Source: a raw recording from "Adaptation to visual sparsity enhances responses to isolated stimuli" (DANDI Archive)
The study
The authors use two-photon imaging of genetically targeted neurons in the optic lobe of living, head-fixed Drosophila viewing light and dark patterns. They ask how motion-vision circuits adapt to stimulus sparsity, that is, whether contrast changes are rare and isolated or dense.

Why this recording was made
It is one of many in the collection, covering cell types of the ON (brightening) and OFF (darkening) pathways. Here Mi1 neurons, ON-pathway medulla cells, express the calcium sensor GCaMP6f (brighter = more calcium; listed genotype +;UASGC6f;R19F01) in a female aged 2-7 days. Top panel: fluorescence. Bottom panel: difference from each pixel's median in this clip (grey none, white brighter, black dimmer). One optical plane, 930 nm excitation; first minute (0 to 59.69 s) of a 7 min recording; 195 frames, each averaging 4 raw frames, about 0.31 s apart. Times assume 13 frames/s; the file also carries a conflicting rate of 3. Background was subtracted, images were smoothed, and contrast is fixed. No scale is recorded, orientation may be rotated or mirrored, and the stimuli and their times are not recorded. Speckle is photon noise; paired black and white edges may be tissue motion; faint stripes may be stray stimulus light. The clip was not chosen for its content and may be uneventful.

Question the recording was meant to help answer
Does calcium in Mi1 neurons change during visual stimulation, and if so, where, when and in which direction?

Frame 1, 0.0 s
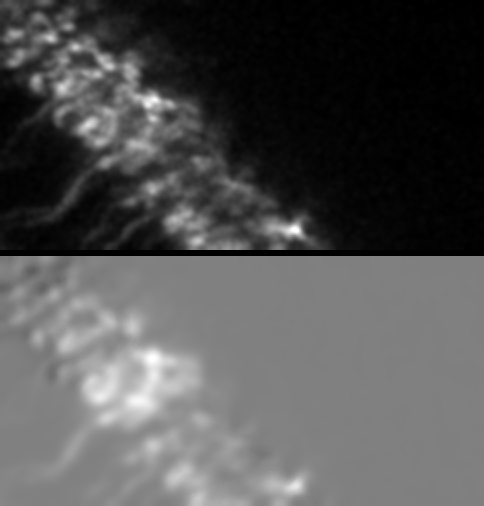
Mi1 neurons are columnar cells of the medulla, roughly one per visual column, so neighbouring cells sample neighbouring points in space. From other work, photoreceptors drive L1, which hyperpolarizes when light increases. L1's glutamate can inhibit Mi1 through GluClα chloride channels, so brightening releases Mi1 from inhibition; but this is not the only route, because GABA receptors contribute and Mi1 tolerates losing GluClα itself (PMC6845231). Mi1 then depolarizes, calcium enters, and it excites the motion-sensitive T4 cells with acetylcholine (PMC8891015). GCaMP6f reports that calcium with some lag. The experiment asks how such signals change when contrast events are rare or dense.

Here the Mi1 arbors form a band of looping, beaded branches, some wrapping around dark cores where unlabelled partners probably run. Thin neurites leave one side, probably linking this layer to the cells' other arbors; I can't tell which medulla layer this is.

The band is not uniformly active. A middle cluster, made of looped branches on the inner edge, arbors bordering the middle and the sparse columns beside them, holds calcium well above its clip median, and a neurite joining that region is raised too. Arbors further along the band are more modestly elevated, and the outermost dense-end arbors sit near their median. Paired light and dark edges there suggest slight tissue displacement, but the broad brightening of the middle cluster is harder to explain that way. A local ON response is plausible, though spontaneous activity or a transient at scan onset would look similar.

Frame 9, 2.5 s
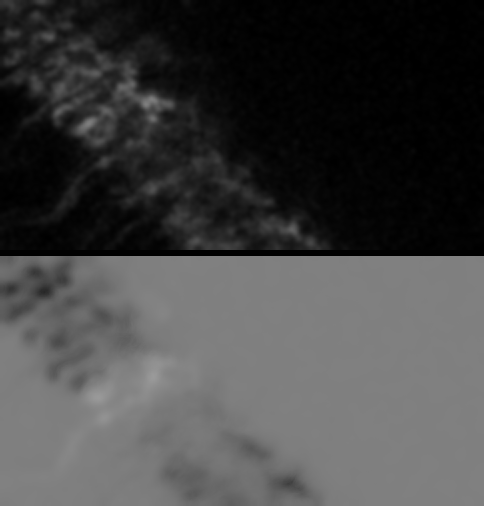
Calcium in the Mi1 arbors first climbs further, then drains away. By 0.3 s the rise is no longer confined to the middle cluster: arbors along the whole band and the neurites hold calcium well above median, with the middle cluster highest. Calcium is already falling in most arbors by 0.6 s. The outermost dense-end arbors drop below their clip median by 0.9 s and the tip by about 1.2 s, while the middle cluster declines last and is about back at its median at 2.5 s.

A shared drive, such as brightening over many columns, would explain the joint rise; the staggered fall suggests columns received different input or began from different levels. Mi1 populations in two other flies of this collection also peak at 0.3 s, so the event follows the start of the recording rather than arising by chance, though a stimulus and the onset of scanning cannot be told apart. Renewed inhibition after darkening, or the transient nature of Mi1 responses, probably helps end it, with pumps clearing calcium and GCaMP6f unbinding shaping the decay. The same arbors stay recognisable as they dim, which makes focus drift a weaker explanation. Being below the median need not mean below rest, since frequent activity would raise the median.

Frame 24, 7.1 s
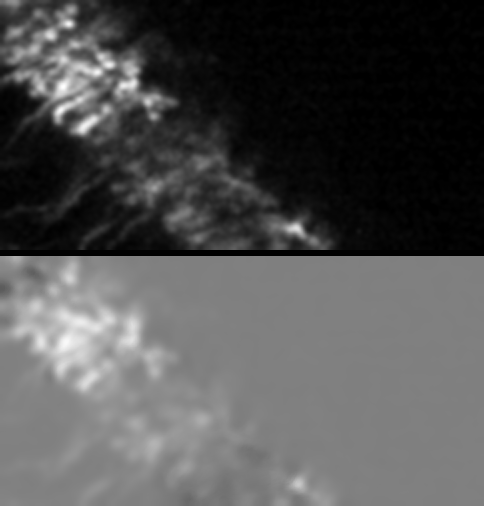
The Mi1 band empties, fires once together, then begins to refill from the dense end. Calcium sinks to its lowest level so far by 3.4–3.7 s. At 4.3 s most of the band rises within one frame step: border, central and tapering arbors reach about twice their median or more and the inner-edge loops about one and a half times, while the ring around the dark core and the outermost arbors only climb back to near their median. The pulse has largely drained by 4.9 s, lasting longest in the arbors bordering the middle, and is gone by 5.5 s. A slower rise then begins around the dark core and in the middle columns, and by 7.1 s most of the dense end is strongly active, with smaller increases elsewhere and in several neurites.

The near-simultaneous rise of so many columns at 4.3 s suggests a broad brightening releasing them together rather than a travelling one. Mi1 populations in two other flies of this collection also pulse at 4.3 s, which points to a shared stimulus schedule and against spontaneous activity, although the stimulus itself is not recorded. Most dense-end arbors keep their shapes as they brighten at 7.1 s, favouring calcium, but slight movement may sharpen the neurites and cause the leftover dark patches there.

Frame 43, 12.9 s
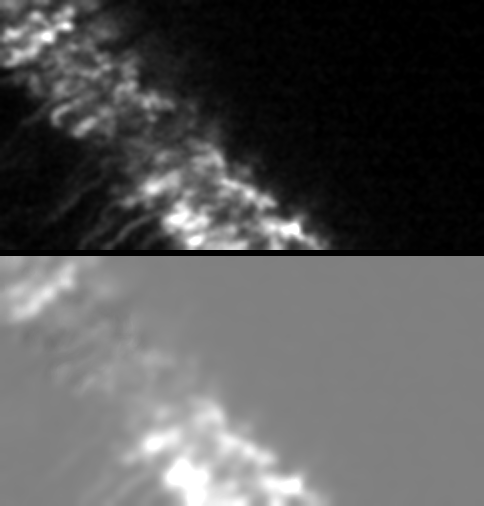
Mi1 activity sweeps along the band from the dense end to the tip, settles into a long plateau, then flares again from the tapering side. Calcium, already high in the dense end at 7.1 s, surges in nearly all columns at 7.4 s, about fourfold above median at its strongest in the central arbors, and peaks last in the tip at 7.7 s. From 9.8 to 12.0 s the dense end and the central-to-tapering stretch both stay raised, while the arbors bordering the middle sit nearer their median. Within the dense end, the rise strengthens in the outermost arbors. The tip rises at 12.6 s, and by 12.9 s the central and tapering arbors surge with the in-between columns, while most of the dense end has drained close to its median, leaving only its outer arbors clearly active.

The dense-to-tip order over about 0.6 s would fit a bright feature moving across visual space, releasing successive columns. Two other flies of this collection pulse at the same moment, so a shared stimulus probably triggers it. The plateau outlasts GCaMP6f's usual decay, so input was probably maintained or repeated. Opposite changes in neighbouring columns, with arbor shapes preserved, argue against a global gain change or simple focus drift.

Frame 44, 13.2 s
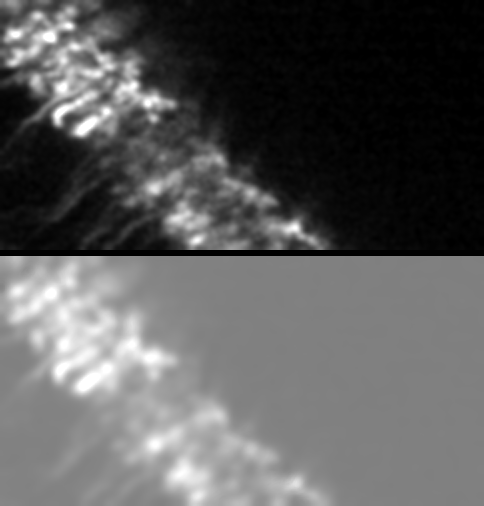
Activity passes on from the central and tapering Mi1 columns into the dense end within a single frame step, about 0.3 s. Most arbors there, close to their median a moment ago, now hold calcium about twice their median, and the looped branches along the inner edge and the arbors bordering the middle are among the strongest. A neurite leaving this group brightens with them, which suggests it belongs to these cells. The outermost arbors were already active and rise further. Meanwhile the central and tapering arbors lose much of their calcium but remain above median, and the in-between columns stay as strongly raised as at 12.9 s.

With the tip rising at 12.6 s, the central arbors at 12.9 s and the dense end now, activity has crossed the band in about 0.6 s, in the opposite direction to the 7.1–7.7 s sweep. A bright feature moving the other way across visual space would do this, as would separate brightenings in that order. If the assumed frame rate is right, the partial fall behind it is compatible with calcium clearance and GCaMP6f unbinding. Opposite changes in arbors that keep their shapes again argue against a global gain change, and a focus shift fits poorly.

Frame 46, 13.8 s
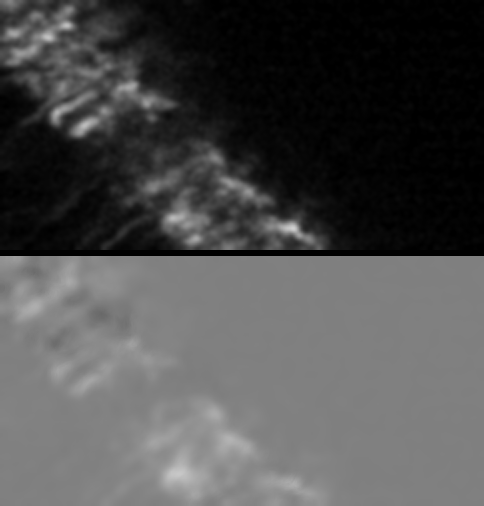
The Mi1 arbors of the dense end lose nearly all the calcium they had just gained, so this was a brief pulse, unlike the earlier plateau. Much of the excess is gone by 13.5 s, and by 13.8 s most of these arbors are near their median, with only the inner-edge loops and some outermost arbors still modestly raised. Their neurite fades too. The central and tapering arbors, weaker at 13.2 s, fall more gradually and are now the more active group, while the columns between the two groups return to median.

A drop this fast is close to what GCaMP6f allows, so the excitatory drive probably ended soon after the peak, through renewed L1 inhibition after darkening or because the Mi1 response itself is transient. The slower central decline suggests some remaining input there. Because the arbors shift slightly by 13.8 s, the small patches below median may reflect movement rather than suppressed calcium, but movement cannot explain the broad loss.

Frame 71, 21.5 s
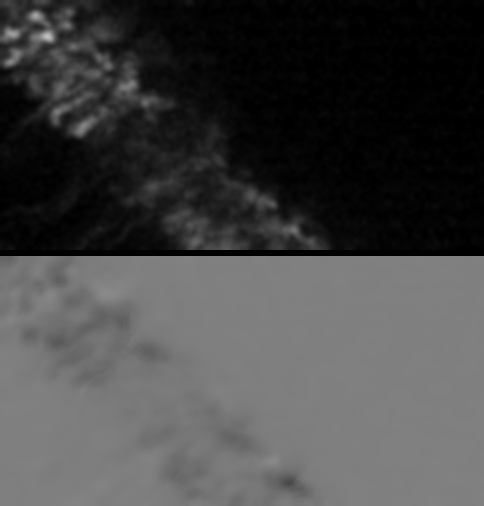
The Mi1 population sustains the dense end, sweeps once more along the band, and ends in a band-wide low. Calcium stays highest in the outermost dense-end arbors at 15.1 s, while the central group remains raised. By 16.3 s most of the dense end, including the inner-edge loops, is active again at roughly half the strength of the 13.2 s pulse, and a moderate excess remains at 17.8 s, so input was probably prolonged or repeated.

By 19.1 s the dense end is near its median and the tapering arbors are below theirs. At 19.7 s the loops and border arbors reach about twice their median while the tip stays low; at 20.0 s the central arbors reach theirs as the dense end drains, and by 20.3 s the outer dense end is below median. This is a third crossing, from dense end toward tip as at 7.1–7.7 s and opposite to 12.6–13.2 s, so the direction has alternated at intervals of about six seconds. Two other flies of this collection also pulse at about 20 s. A bright feature sweeping back and forth is now a strong candidate.

By 21.5 s nearly the whole band is modestly below median, and the neurites have faded. The rise at 19.7–20.0 s after earlier falls argues against bleaching. Paired edges at the tip suggest slight movement, which cannot easily explain the broad loss.

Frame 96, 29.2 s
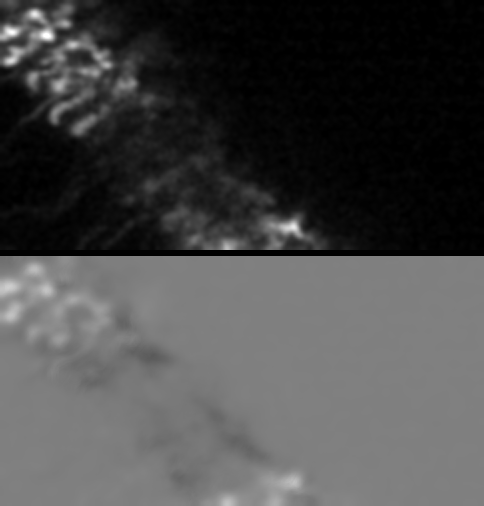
The Mi1 population recovers weakly from its band-wide low, is crossed by another wave of activation, and then breaks into finer patches. Calcium rises modestly around the dark core and in the loops by 22.8 s while the tapering tip stays low, then eases by 24.0 s. At 25.2 s the tip, central arbors and border arbors are raised; at 25.5 s the loops, border and in-between columns peak; at 25.8 s the outermost dense-end arbors gain while the tip is already below median. Activity thus crossed from the tapering side to the dense end, the reverse of the 19.7–20.0 s pass and again about six seconds later. Two other flies of this collection pulse at the same time.

Smaller, weaker changes follow. Outermost dense-end arbors are slightly raised at 26.8 s; at 28.0 s they drop and neighbouring arbors around a dark core rise. By 29.2 s both are raised along with compact patches near the tapering end, while the inner-edge loops and border arbors sit below median.

The wave fits a bright feature returning across visual space. Since each Mi1 cell samples about one point in space, small bright and dark features could produce the later patches, though these are close in size to what tissue movement creates. A slight focus change may sharpen the ring-like arbors, but it poorly explains the alternation between neighbours.

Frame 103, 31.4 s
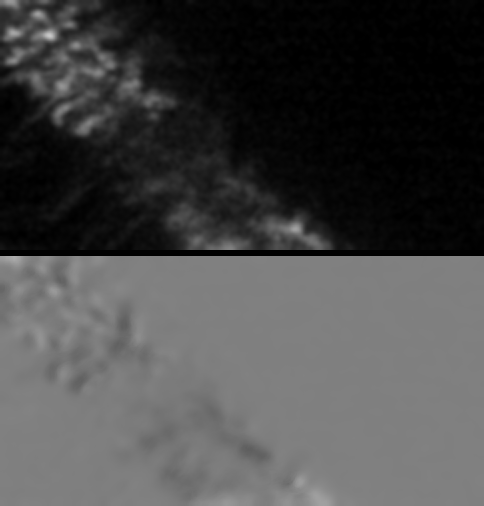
Calcium in the Mi1 arbors drains column group by column group, then returns briefly in the central and tapering columns. The outermost dense-end arbors and the ring around the dark core are still raised at 29.5 s. The ring then drops to about its median by 29.8 s while the outermost arbors stay high, fading mostly by 30.2 s. The tapering patches fall below median over the same time.

By 30.8 s central and tapering arbors have risen together, and the ring modestly too. The ring and central arbors lose this first, leaving mainly the tapering tip raised at 31.4 s as central arbors dip below median.

Such staggered endings suggest that neighbouring columns regain L1 inhibition at different moments, probably because darkening reaches their points in space at different times. From 30.8 s, paired edges across the dense end indicate tissue movement, so its fine-scale differences there are unreliable; the broader central rise and fall is more likely calcium.

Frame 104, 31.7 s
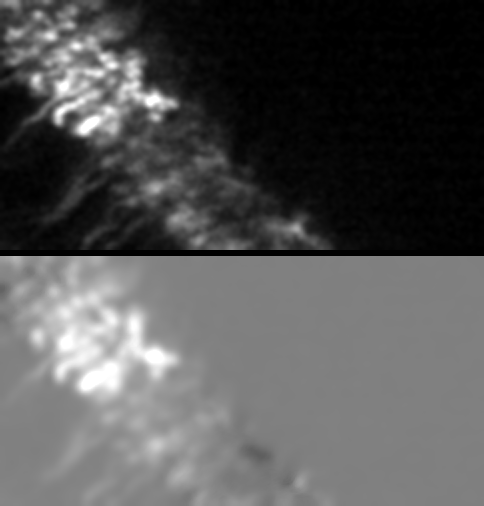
Mi1 arbors across most of the dense end fire together within one frame step, one of the strongest rises so far. Calcium climbs far above its median in the inner-edge loops and in the arbors bordering the middle of the band, both slightly below median at 31.4 s. The outermost dense-end arbors change much less. The sparse in-between columns roughly double their signal, as they have in the earlier crossings, and the inner central arbors rise similarly, while the tapering tip stays near its median and a patch beside it stays below.

This graded pattern suggests that a brightening released many neighbouring columns from inhibition, most strongly near the dense end's border with the middle and not yet at the tip. It comes about six seconds after the 25.2–25.8 s crossing, and two other flies of this collection pulse at the same time, so a scheduled stimulus is the likely trigger. Neurites leaving both the dense end and the central stretch brighten too, so calcium rises in the processes as well as the arbors. The arbors keep their layout, and the gain is broad rather than paired with losses, so movement cannot explain it. The unchanged tip argues against a global gain change or uniform stray light.

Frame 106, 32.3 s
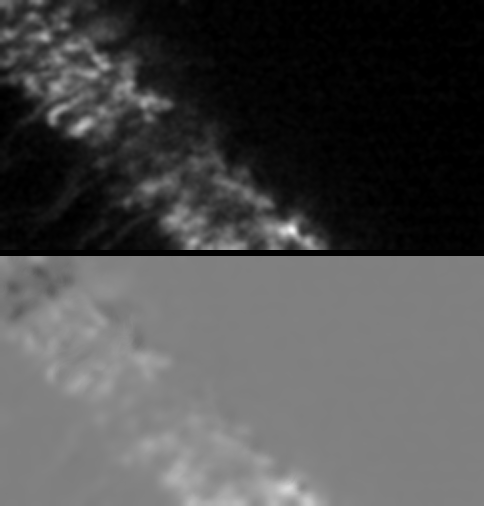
Activity passes from the dense-end Mi1 arbors to the central and tapering ones within about 0.3 s, then wanes in both. At 32.0 s the dense end has lost much of its pulse, keeping a clear excess mainly in the inner-edge loops and the arbors bordering the middle. Central and tapering arbors meanwhile surge far above median, including the patch beside the tip that was below it at 31.7 s. By 32.3 s this second pulse has fallen too, leaving the tip most active, and the neurites have faded.

This is the fifth crossing at roughly six-second spacing, and its dense-to-tip direction again reverses that of the one before (25.2–25.8 s). Strict alternation of this kind is easier to explain by a bright feature sweeping back and forth across visual space than by unrelated brightenings, though flashes shown in the same order could mimic it. The quick decay of both groups suggests brief drive, as in the 13.2 s pulse. The outermost dense-end arbors drop below median by 32.0 s, probably as inhibition returns there. A small tissue shift at 32.3 s makes fine dark edges unreliable, but cannot explain the opposite regional changes.

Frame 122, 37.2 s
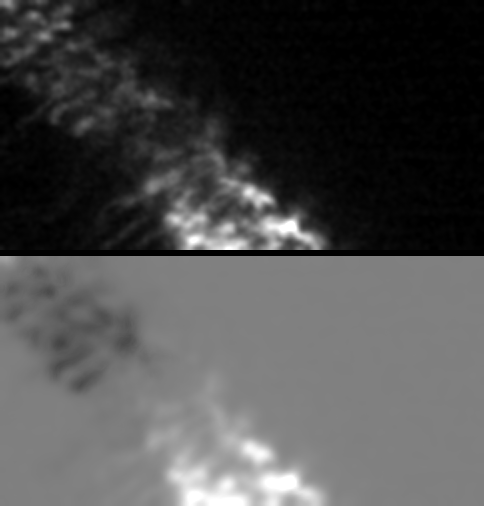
Mi1 activity narrows to a few columns, then returns as a large surge in the central and tapering arbors. By 33.2 s the dense end has drained below its median, while the central stretch keeps a small excess through 33.8 s. At 34.8 s the ring around the dark core and the tapering tip are raised, with the inner-edge loops low. The ring is back near median by 35.7 s, but the tip stays active. By 36.3 s the tip has lost its excess and the patch beside it, low at 35.7 s, is raised instead.

By 37.2 s calcium is far above median throughout the central and tapering columns and higher in their neurites, while most of the dense end has fallen further. Small bright features probably released the early patches from L1 inhibition, and a broader brightening the later group, while darkening restored inhibition at the dense end. Ring and loop arbors keep their layout, so movement or focus drift poorly explains these opposite changes.

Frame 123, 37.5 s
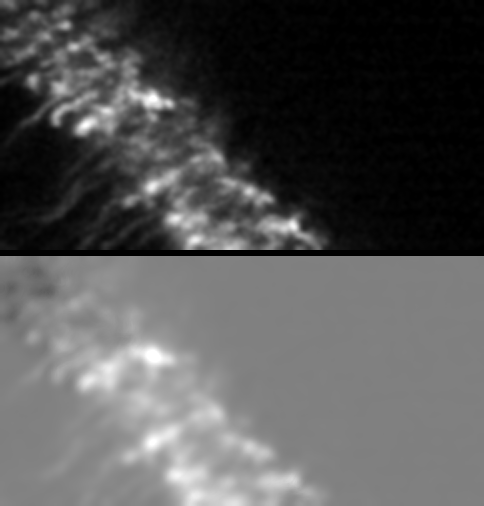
Mi1 activity spreads from the central and tapering columns back along the band within one frame step, reaching the in-between columns, which triple their signal, and much of the dense end. Calcium climbs most in the dense-end arbors bordering the middle and in the inner-edge loops, several of which were below median at 37.2 s. The near part of the central stretch also rises, while the tapering arbors lose some of their surge but stay well above median. The outermost dense-end arbors remain mostly low. Neurites along much of the band brighten, consistent with calcium rising throughout these cells.

This order is the reverse of the handover at 31.7–32.0 s and repeats that of 12.6–13.2 and 25.2–25.8 s, so the crossings have alternated in direction at intervals of about six seconds. A bright feature sweeping back and forth, releasing successive columns from inhibition, now explains the series best, and two other flies of this collection pulse at the same time. Slight refocusing may sharpen the neurites, but the broad gain in recognisable arbors, alongside tapering losses, favours calcium over movement or a global gain change.

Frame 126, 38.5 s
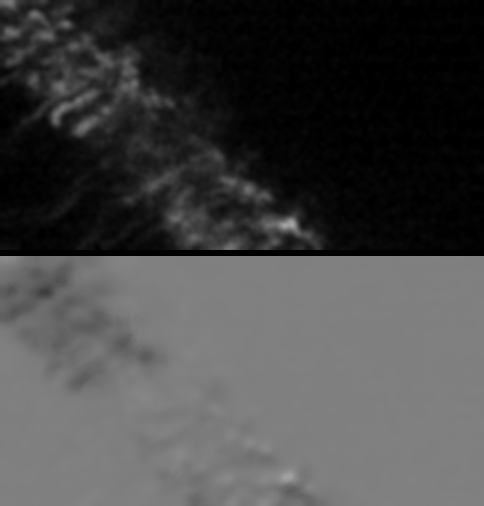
The Mi1 activation finishes travelling along the band, then collapses. By 37.8 s the outermost dense-end arbors, below median a moment earlier, rise well above it along with the ring around the dark core, while the dense-end border and the central and tapering arbors are already losing calcium. Together with the surge at 37.2 s and its spread at 37.5 s, this makes a three-step progression from the tapering side to the far dense end. A bright feature crossing visual space now looks more likely than unrelated brightenings, though these could still mimic it.

Most of the dense end is back near or below median by 38.2 s, with only its outermost corner still raised; that fades by 38.5 s, leaving the dense end broadly below median and the neurites dim. Renewed L1 inhibition after darkening probably ended the drive. The broad loss in recognisable arbors favours falling calcium, but the tip's small dip and rebound, with a dark edge alongside, may be movement.

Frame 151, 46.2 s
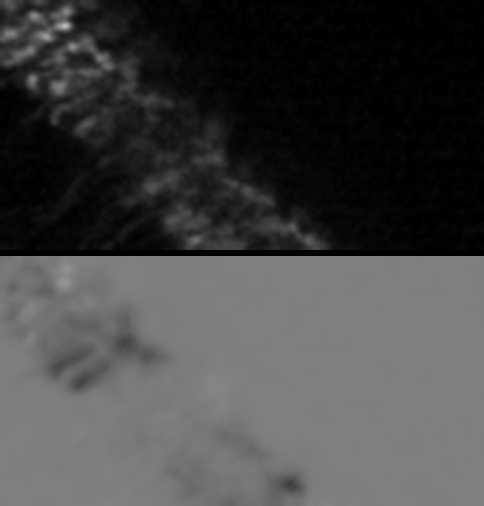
Mi1 activity wanders between small groups, is swept once more along the band, then sinks to one of the lowest states yet at the dense end's border. The tapering arbors and tip hold calcium far above median at 39.7 s while the dense end stays low. By 40.9 s the dense end's outer arbors and ring are slightly raised and the tip is declining. At 42.5 s the inner-edge loops and border arbors dominate, and these fade by 43.4–43.7 s.

At 44.0 s the loops and border arbors rise again to about twice their median, and at 44.3 s the central, in-between and patch arbors join while the loops weaken; by 44.9 s it is over. This is another dense-to-tapering crossing, about six and a half seconds after the opposite one at 37.2–37.8 s, so the alternation holds, and two other flies of this collection also pulse at 44.3 s. By 46.2 s loops, border arbors and tip are clearly below median, while the outermost arbors stay mixed.

The loops and border arbors lie on opposite sides of the band yet rose together at 42.5 s with little change around them, so they may belong to the same or adjacent columns. Paired edges at 43.7–44.9 s indicate movement, but the pulse and later loss occur in recognisable arbors and are better explained by calcium.

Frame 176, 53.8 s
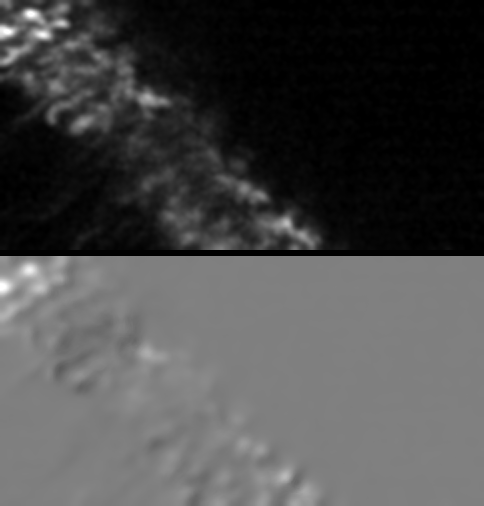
Mi1 activity recovers from the low in small steps, crosses the whole band from the tapering side, then splits into smaller groups. By 47.4 s calcium has risen moderately in the ring around the dark core, while loops, border arbors and tapering columns stay below median. The border arbors strengthen by 48.9 s with the loops only slightly raised. At 49.5 s the tip, its neighbouring patch and the central arbors jump above median; at 49.8 s the in-between columns, border arbors and loops rise strongly with brighter neurites; at 50.2 s the border, loops and outermost dense-end arbors peak while the tip has already fallen below median.

Activity therefore ran from tapering side to dense end, the same direction as at 37.2–37.8 s and opposite to 44.0–44.3 s, again about six seconds on. Two other flies of this collection pulse at the same time, favouring a bright feature sweeping back and forth.

Most of this is gone by 51.4 s. Border arbors alone in the dense end double their signal at 52.0 s while central and tapering arbors rise, strongest in a patch beside the tip by 52.6 s, and by 53.8 s the outermost and border arbors lead. Loops stay far below the border at 52.0 s, so these two groups do not always share drive. At 53.8 s paired edges indicate movement, so fine mismatches there are unreliable.

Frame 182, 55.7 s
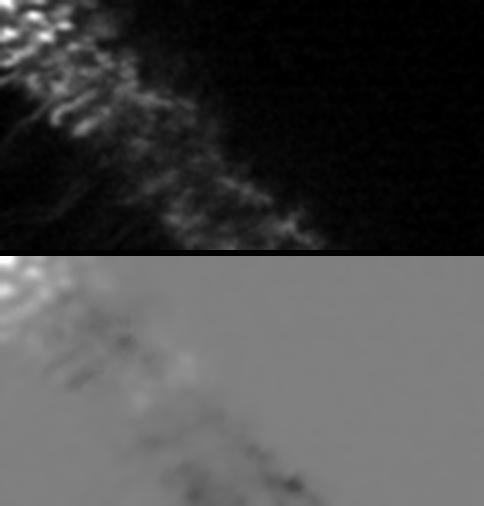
Calcium surges in the tapering Mi1 arbors and drains away, and activity then returns to the opposite end of the band. By 54.2 s the tip and neighbouring tapering arbors rise far above median. The tip holds most of this at 54.5 s, loses much by 54.8 s, and falls below median with much of the central stretch by 55.7 s. Meanwhile the outermost dense-end arbors fade, border arbors fall back to about their median by 54.5 s, and ring and loop columns sink by 55.4 s. Within the next frame step the outermost arbors rise again, while small patches in the in-between columns stay slightly raised.

A brief brightening probably released the tapering columns from inhibition, and a later one the outer dense end. The tip's stepwise decline over about 1.5 s suggests weak residual drive followed by renewed inhibition. Paired dense-end edges persist through 55.4 s but largely vanish at 55.7 s as tissue realigns, so some ring and loop recovery may be movement; the broad outermost gain is more likely calcium.

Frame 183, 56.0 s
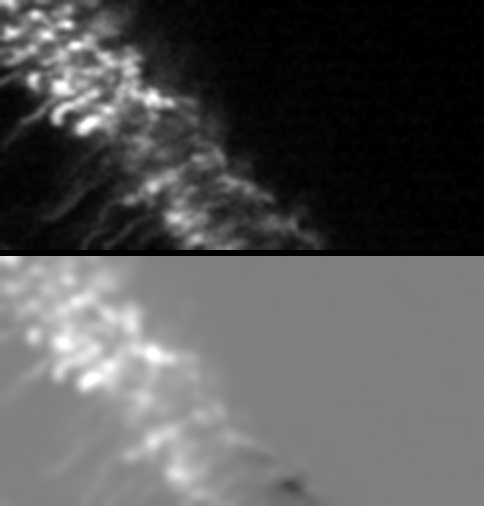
Mi1 activity spreads from the outermost dense-end arbors across most of the band within one frame step, one of the broadest recruitments so far. Calcium climbs far above median in the inner-edge loops and border arbors, both at or below it at 55.7 s, and strongly around the dark core. Central arbors also rise from below median, and the in-between columns more than double their signal. The extreme corner of the dense end has begun to ease, but the rest of the outermost group is still climbing, and the tapering tip stays below median.

The outer dense end leads slightly and the tip has not yet joined, which suits a fast-moving bright feature releasing successive columns from inhibition; two separate brightenings could also do this. The rise comes about six seconds after the last crossing, and two other flies of this collection pulse at this time. Neurites leading to the loops and central arbors brighten too, so calcium probably rises along these cells' processes. The broad gain in recognisable arbors, with the tip excluded, argues against movement or uniform stray light.

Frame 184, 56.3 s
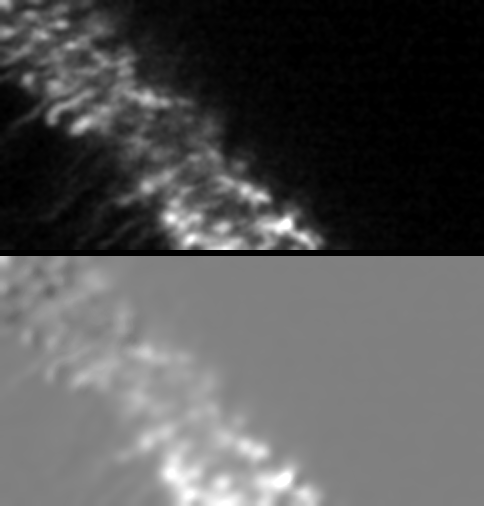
Mi1 activity completes its passage along the band, reaching the central and tapering arbors as the dense end drains. Calcium surges far above median throughout the tapering columns, including the tip, which was below it at 56.0 s. The loops lose most of their excess, the border arbors about half of it, and the in-between columns stay strongly raised, while the outermost dense-end arbors are mixed around median.

From 55.7 s, activity has run from outer dense end to border to tip in about 0.6 s, the reverse of the 49.5–50.2 s crossing and at a similar pace. Since 7 s every crossing has reversed the direction of the one before, with about 12 s between crossings of the same direction. Two other flies of this collection pulse at these same times, nearly always with the same alternation. A bright feature sweeping back and forth across visual space, releasing successive columns from inhibition, is the simplest account; flashes ordered in the same way could mimic it, but spontaneous activity could not easily do so.

A small tissue shift makes fine dense-end edges unreliable, but it can't produce the broad opposite changes. The neurites dim even beside the surging central arbors, perhaps because the shift moves them slightly out of plane.

